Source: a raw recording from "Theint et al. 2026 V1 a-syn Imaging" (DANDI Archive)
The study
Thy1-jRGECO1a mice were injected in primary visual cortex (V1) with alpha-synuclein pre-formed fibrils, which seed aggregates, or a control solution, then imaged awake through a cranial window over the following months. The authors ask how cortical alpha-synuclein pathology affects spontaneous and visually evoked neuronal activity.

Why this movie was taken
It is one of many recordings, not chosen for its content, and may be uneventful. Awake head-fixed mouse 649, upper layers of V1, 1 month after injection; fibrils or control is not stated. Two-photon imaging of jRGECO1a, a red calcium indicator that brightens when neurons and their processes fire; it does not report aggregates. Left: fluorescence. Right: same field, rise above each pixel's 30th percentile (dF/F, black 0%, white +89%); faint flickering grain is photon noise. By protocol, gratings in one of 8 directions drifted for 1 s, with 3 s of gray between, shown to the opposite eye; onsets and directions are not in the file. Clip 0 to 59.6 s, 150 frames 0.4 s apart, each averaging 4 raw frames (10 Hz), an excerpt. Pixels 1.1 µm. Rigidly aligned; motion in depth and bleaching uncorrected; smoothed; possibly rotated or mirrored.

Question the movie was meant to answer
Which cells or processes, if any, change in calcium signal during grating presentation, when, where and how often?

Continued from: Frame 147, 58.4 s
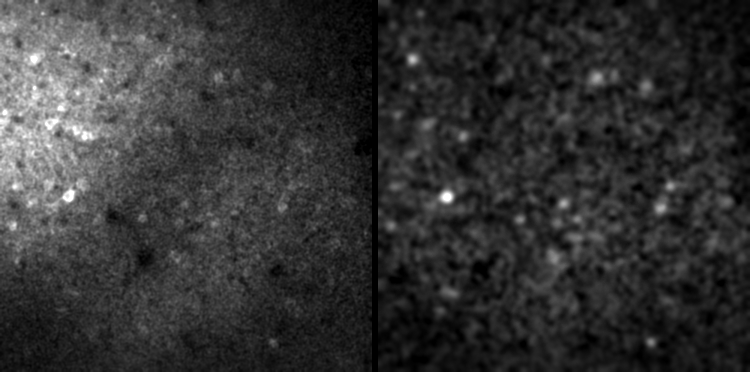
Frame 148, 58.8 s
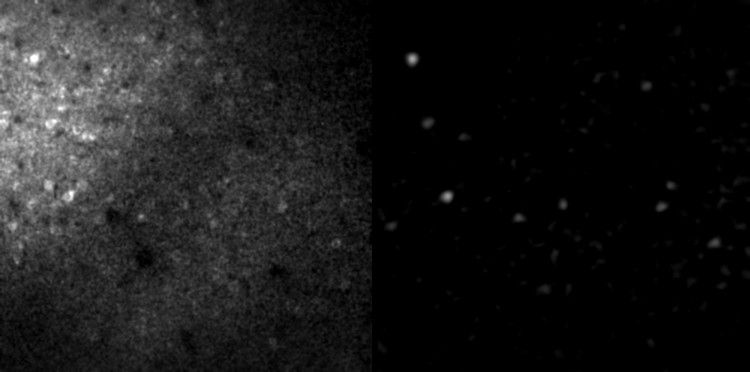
The field-wide lift of 58.4 s is gone within 0.4 s, leaving the field about a tenth below its average. The indicator is fast enough to allow a drop like this if shared input stopped, and a change in depth or overall brightness would look the same. Several neurons stay above that drop, which makes their calcium rises more convincing.

The ring-shaped soma in the lower part of the brighter neuropil remains raised at the same place, at roughly 60% of its peak, as calcium clearing after a burst would leave it. A second cell, in the upper part of that neuropil, loses almost nothing relative to its surroundings and is now about as strong, so it may still be spiking.

A close pair and two other small sites on the dimmer side also persist, weakly, which supports firing in at least some of that group, although others seen at 58.4 s are nearly lost. Far out on the dimmer side, a small cytosolic ring is newly distinct and weakly raised; it may be firing or newly in focus. The repeating cell is at rest, so these rises follow its response by about a second or more.

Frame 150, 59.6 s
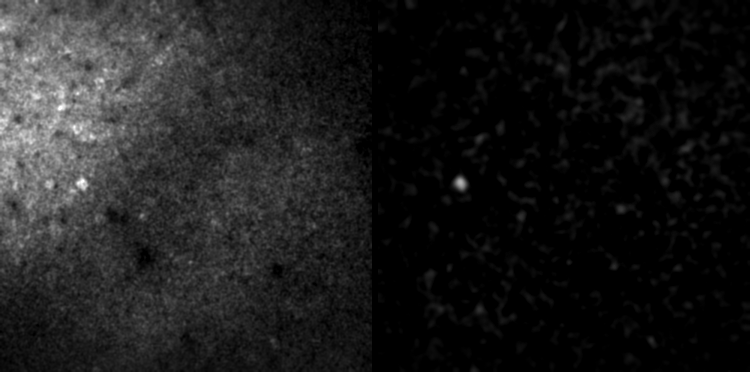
The active neurons change almost completely within 0.8 s, as spiking in one small set ends and another begins. By 59.2 s, both strong cells of 58.8 s have lost nearly all their signal, the upper one leaving a faint trace. Its calcium was held up at 58.8 s and then fell by more than three quarters in 0.4 s, which fits spiking that stopped in between, given how fast this indicator decays.

On the dimmer side, a soma appears as a cytosolic ring at 59.2 s beside the ring noted earlier, which stays weakly raised; both are gone now. The first of these also fired strongly at 7.2, 14.0 and 18.0 s, so a brief burst is more likely than passage through the focal plane.

Now a single soma near the lower edge of the brighter neuropil is strongly raised. It is not the cell that burst at 58.4 s but its neighbour, the edge cell that was strong at 49.6 and 51.2 s. A burst is likely because its rise far exceeds the patchy background, but the clip ends before its decay can confirm that. It comes about 2 s after the repeating cell's response at 57.6 s, so it may be a late or spontaneous event rather than a direct grating response.

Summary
Spiking admits calcium into V1 pyramidal neurons and brightens jRGECO1a, which dims quickly as calcium is cleared; in such mice the signal can halve in 0.11 to 0.18 s [PMC6181368]. One soma in the brighter neuropil rose fifteen times in a row, at about 2.4, 6.4, 10.0, 14.0, 18.0, 22.0, 25.6, 30.0, 34.0, 38.0, 42.4, 45.6, 50.0, 54.0 and 57.6 s. The mean interval was 4.0 s, the grating cycle, and the rises at 42.4, 54.0 and 57.6 s were among the smallest. Around it, small and changing sets of cells fired briefly, some of them repeatedly at fixed places. At 7.2 s, and more weakly at 26.8 s, a patch of dimmer-side neuropil brightened together with cells inside it.

Other lifts, such as 36.0, 46.4, 47.2 and 58.4 s, were nearly even across the field. They were not locked to the 4 s cycle, and shared input, movement or overall brightness could cause them.

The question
The movie answers this in part. The repeating soma changes calcium on every cycle, so it is probably driven by gratings of most or all directions. Many other sites share the rhythm less regularly: 4 s was the strongest period, between 2.4 and 8.6 s, at 55 of 148 active sites, against about 8 expected by chance. Two other grating recordings showed the same excess; a black-screen recording of this mouse four months later did not (5 of 75, about 4 expected). Peaks were rarest just before the repeating soma rose and commonest 1 to 3 s after its rise began, so some cells may respond late or after the grating ends. Onsets are not in the file, so I infer that gratings began near 1.7 s and every 4 s after. Direction tuning and any fibril effect are not answered. Even field-wide lifts should not be counted as responses.

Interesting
1. The repeating soma answers every cycle, while its neighbours answer only some. It may be broadly tuned, or respond to the onset of any pattern. I am confident of the rhythm and fairly confident of visual drive; its true size is uncertain because the display saturates. Align raw traces to the stimulus log, and test each direction and plain luminance steps.

2. The edge cell near the lower border of the brighter neuropil rises at 8.4, 11.2, 23.2, 25.2, 46.4, 49.6, 51.2 and 59.6 s. These times are not clean multiples of 4 s, so it may be spontaneously active or driven by some directions only. I am fairly sure of its identity and unsure of the cause. Compare its trace with the stimulus log and with darkness.

3. Rapid even swings at 45.6 to 47.6 s left the vessel-like gaps unchanged, while the resting cell pattern matched its average least at 47.2 s. Movement, shared input linked to running, or excitation changes all remain open. I am sure of the swings, not of the cause. Record locomotion, pupil and laser power, with a static second fluorophore.

4. Some compact bodies in the brighter neuropil stay bright at 0.0, 28.8 and 59.6 s. They may have high resting calcium or expression, or lysosomal accumulation, known for jRGECO1a [PMC4846379] and for these mice [PMC6181368]. My confidence is low. Test with high-resolution stacks, calcium-independent excitation and LAMP1 staining.

